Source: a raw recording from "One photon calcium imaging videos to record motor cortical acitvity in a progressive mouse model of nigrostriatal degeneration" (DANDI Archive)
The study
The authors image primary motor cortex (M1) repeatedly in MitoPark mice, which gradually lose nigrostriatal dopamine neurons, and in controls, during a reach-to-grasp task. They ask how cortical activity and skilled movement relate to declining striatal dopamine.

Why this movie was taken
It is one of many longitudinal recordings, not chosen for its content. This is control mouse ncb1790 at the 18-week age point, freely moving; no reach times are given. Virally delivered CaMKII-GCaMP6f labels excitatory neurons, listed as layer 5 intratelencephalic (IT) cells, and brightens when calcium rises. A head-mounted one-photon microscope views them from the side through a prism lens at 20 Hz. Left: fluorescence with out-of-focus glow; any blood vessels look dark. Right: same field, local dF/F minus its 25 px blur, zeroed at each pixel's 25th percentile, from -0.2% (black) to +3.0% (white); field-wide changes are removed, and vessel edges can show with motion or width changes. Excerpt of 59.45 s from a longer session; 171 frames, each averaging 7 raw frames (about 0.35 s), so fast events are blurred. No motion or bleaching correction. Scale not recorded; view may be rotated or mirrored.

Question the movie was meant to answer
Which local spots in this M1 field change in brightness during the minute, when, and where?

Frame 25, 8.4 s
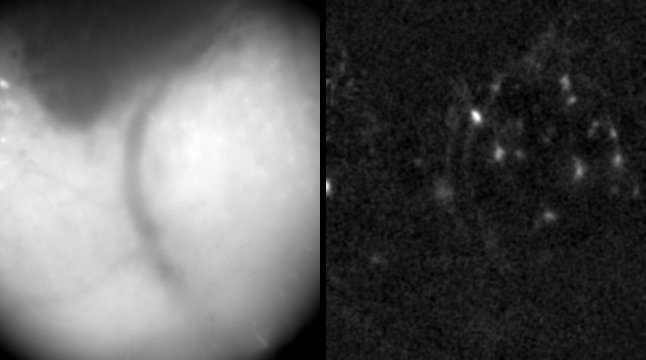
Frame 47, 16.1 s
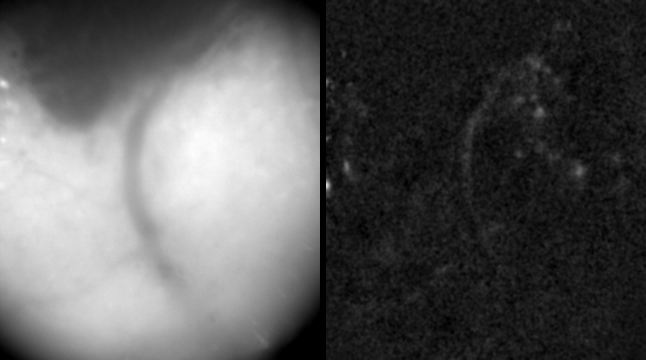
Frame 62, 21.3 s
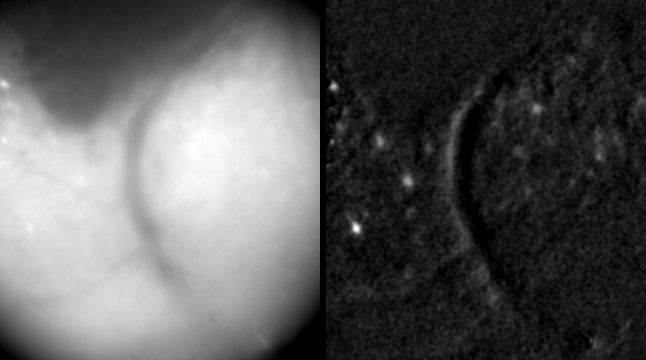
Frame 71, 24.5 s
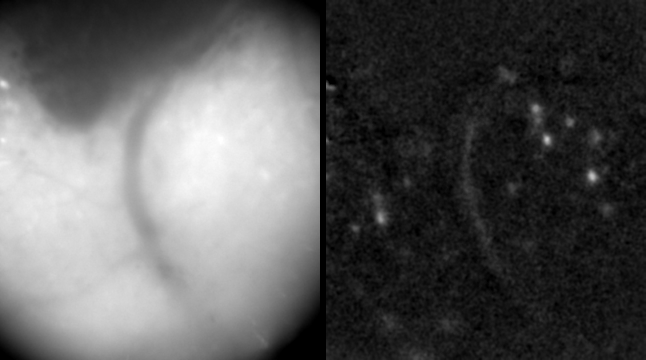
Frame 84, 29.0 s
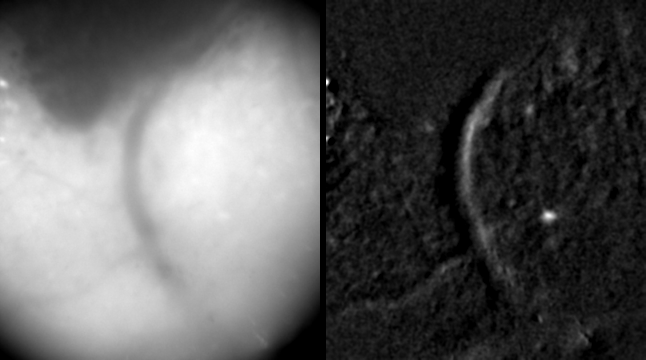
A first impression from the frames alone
Cells almost a full field apart share nearly the same activity trace, including minor events. Seen: the outer pair returns at the same two sites whenever the margin cell is bright (8.4, 11.9-13.3, 43.4-44.1, 57.7-58.1 s). It is also faintly raised in the margin cell's weaker events (10.1, 47.6, 54.2 s). Both sites are mostly dark during the margin cell's long silence in the middle of the minute. Other members change between episodes: the wall spot and inner cell at 44 s, the lower cell at 58 s. Inference: a fixed core with variable partners, tighter than the generally loose turnover here, would suggest strong common drive or selective IT coupling. The lower outer cell lies at nearly the same height as the margin cell, so an optical ghost in the prism must be excluded first.

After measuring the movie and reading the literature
Two distant cortical cells keep lighting up together
In one mouse's motor cortex, a spot at one edge of the view brightened in 8 of the 10 bursts of a spot at the opposite edge within one minute, with timing and size too variable for a reflection, while a third spot said to belong to the group joined only about half of them.

Limits first. The test that the explanation needs, alignment to movement, cannot be run because no reach times are given, and neither can the full-session 20 Hz test. The correlation of frame-to-frame changes does not clear a family-wise null (0.80; p 0.26 for all pairs, 0.13 for far pairs). The claim covers one pair in one minute of one mouse.

What is seen: the margin cell (M) and the upper outer cell (U), 292 px apart in a 320 px field, correlate at 0.92, and U is M's best match among 124 other spots. U rises clearly in 8 of M's 10 events; it is at noise at 0.7 and 26.2 s. A stricter detector working on U alone finds 5 peaks, against 9 for M. The match survives removal of any single bout, of the four largest episodes (0.88), and of the population mean plus five components (0.83). Level correlation does clear the shift null (p 0.024; 0.0013 for far pairs).

The first reader's trio is not upheld. The lower outer cell (L) joins 5 of 10 events clearly, and has its own event at 35.7 s during M's silence.

An optical ghost is unlikely. A ghost would copy M at once and at fixed strength, yet U lags by about 0.7 s in the 8 s event in every version of the data, with an unchanged footprint, and the peak ratio runs from 0.19 to 0.43. Only 2 of 8 lags exceed one bin, and the motion test had little motion to work with, so this rests mostly on one event and the ratios.

Could processing have made it? Registration, blur subtraction and saturation do not: r stays 0.89-0.92 without them. Averaging seven frames does flatter fine synchrony: coarser bins raise the correlation of changes from 0.57 to 0.86. The minute excerpt also cannot show whether the pair persists. M is outside the 16-week field, and 0 of 5 other movies has a far pair as tight.

Untested, inferred: similar tuning to the animal's movement bouts is the likeliest cause. About nine other cells follow M loosely, but the active fraction rises only from 5.6 to 7.5%. Direct coupling is possible and not required. IT identity is also unsupported, since the preprint assigns it by a separate red label.

The preprint reports correlation distributions only. Distant, strongly correlated motor cortex neurons are known (PMC6120955); only this particular pair is new.

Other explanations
1. Chance pairing of bursty traces, picked after the fact (about 15%). FOR: 5,253 pairs searched in one minute; rate-of-change family-wise p 0.13-0.26. AGAINST: 8 of 10 shared events; r survives dropping any bout; far-pair p 0.0013.
2. Specific common input or recurrent coupling, a true fixed core (about 8%). FOR: r 0.83 after removing the population mean and 5 PCs. AGAINST: variable lag and gain; L fails as a member; 0.35 s bins and one minute cannot separate coupling from shared tuning.
3. Optical ghost, reflection or crosstalk (about 3%). FOR: extreme opposite positions, 8 of 10 bouts shared, 6 of 8 lags within one bin. AGAINST: the robust 0.7 s lag at 8 s, with U's footprint unchanged there (r 0.98 to its 58 s footprint, centroid within 0.4 px, so not a neighbouring cell); ratio varies more than twofold; U moves with tissue in the same direction as three reference cells (horizontal r 0.70 vs 0.59-0.89), though motion was only 0.07-0.16 px SD. The height-matched candidate L has its own event.
4. Motion, vessel, neuropil or display processing (about 2%). AGAINST: compact blobs, trace-shift r at most 0.26, same r in unregistered and unblurred data.

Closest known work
Nearest: PMC6120955 (opened): two-photon imaging in mouse motor cortex found pairwise correlation falling with distance below 1 mm, with a second peak at ~2.3 mm and high RFA-CFA pairs. Same: distant, strongly correlated motor cortex neurons. Differs: planar two-photon, population statistics. Left as new: only this one pair, in a prism view, within one minute.
PMC13331482 (opened): in reach-to-grasp, similarly responding sensorimotor neurons form intermingled subpopulations spanning areas. Differs: layer 2/3, head-fixed, trial averages.
PMC8376248 (opened): ensembles with core and flexible members over weeks. Differs: visual cortex, layer 2/3.
PMC10601372 (opened): a subset of L5a IT cells stably encodes a lever movement. Differs: no distant pair analysis in the passages read.
PMC13252005 (opened): the source preprint, correlation distributions only.

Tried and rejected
Ghost: rejected by the 8 s lag, variable ratio and unchanged footprint; the mirrored-motion test is weak alone. Motion and processing: r unchanged without registration or blur subtraction. Saturation: r 0.89 without the 8 saturated frames. One dominant bout: leave-one-out stable. Distance as the surprise: mean r is ~0 in every bin beyond 20 px. Finding the pair at 16 weeks: M is outside that field. Frame averaging: coarser bins raise the correlation of changes from 0.57 (0.35 s) to 0.86 (1.4 s), and r only from 0.92 to 0.94, so averaging flatters the apparent synchrony and the 50 ms value is unknown.

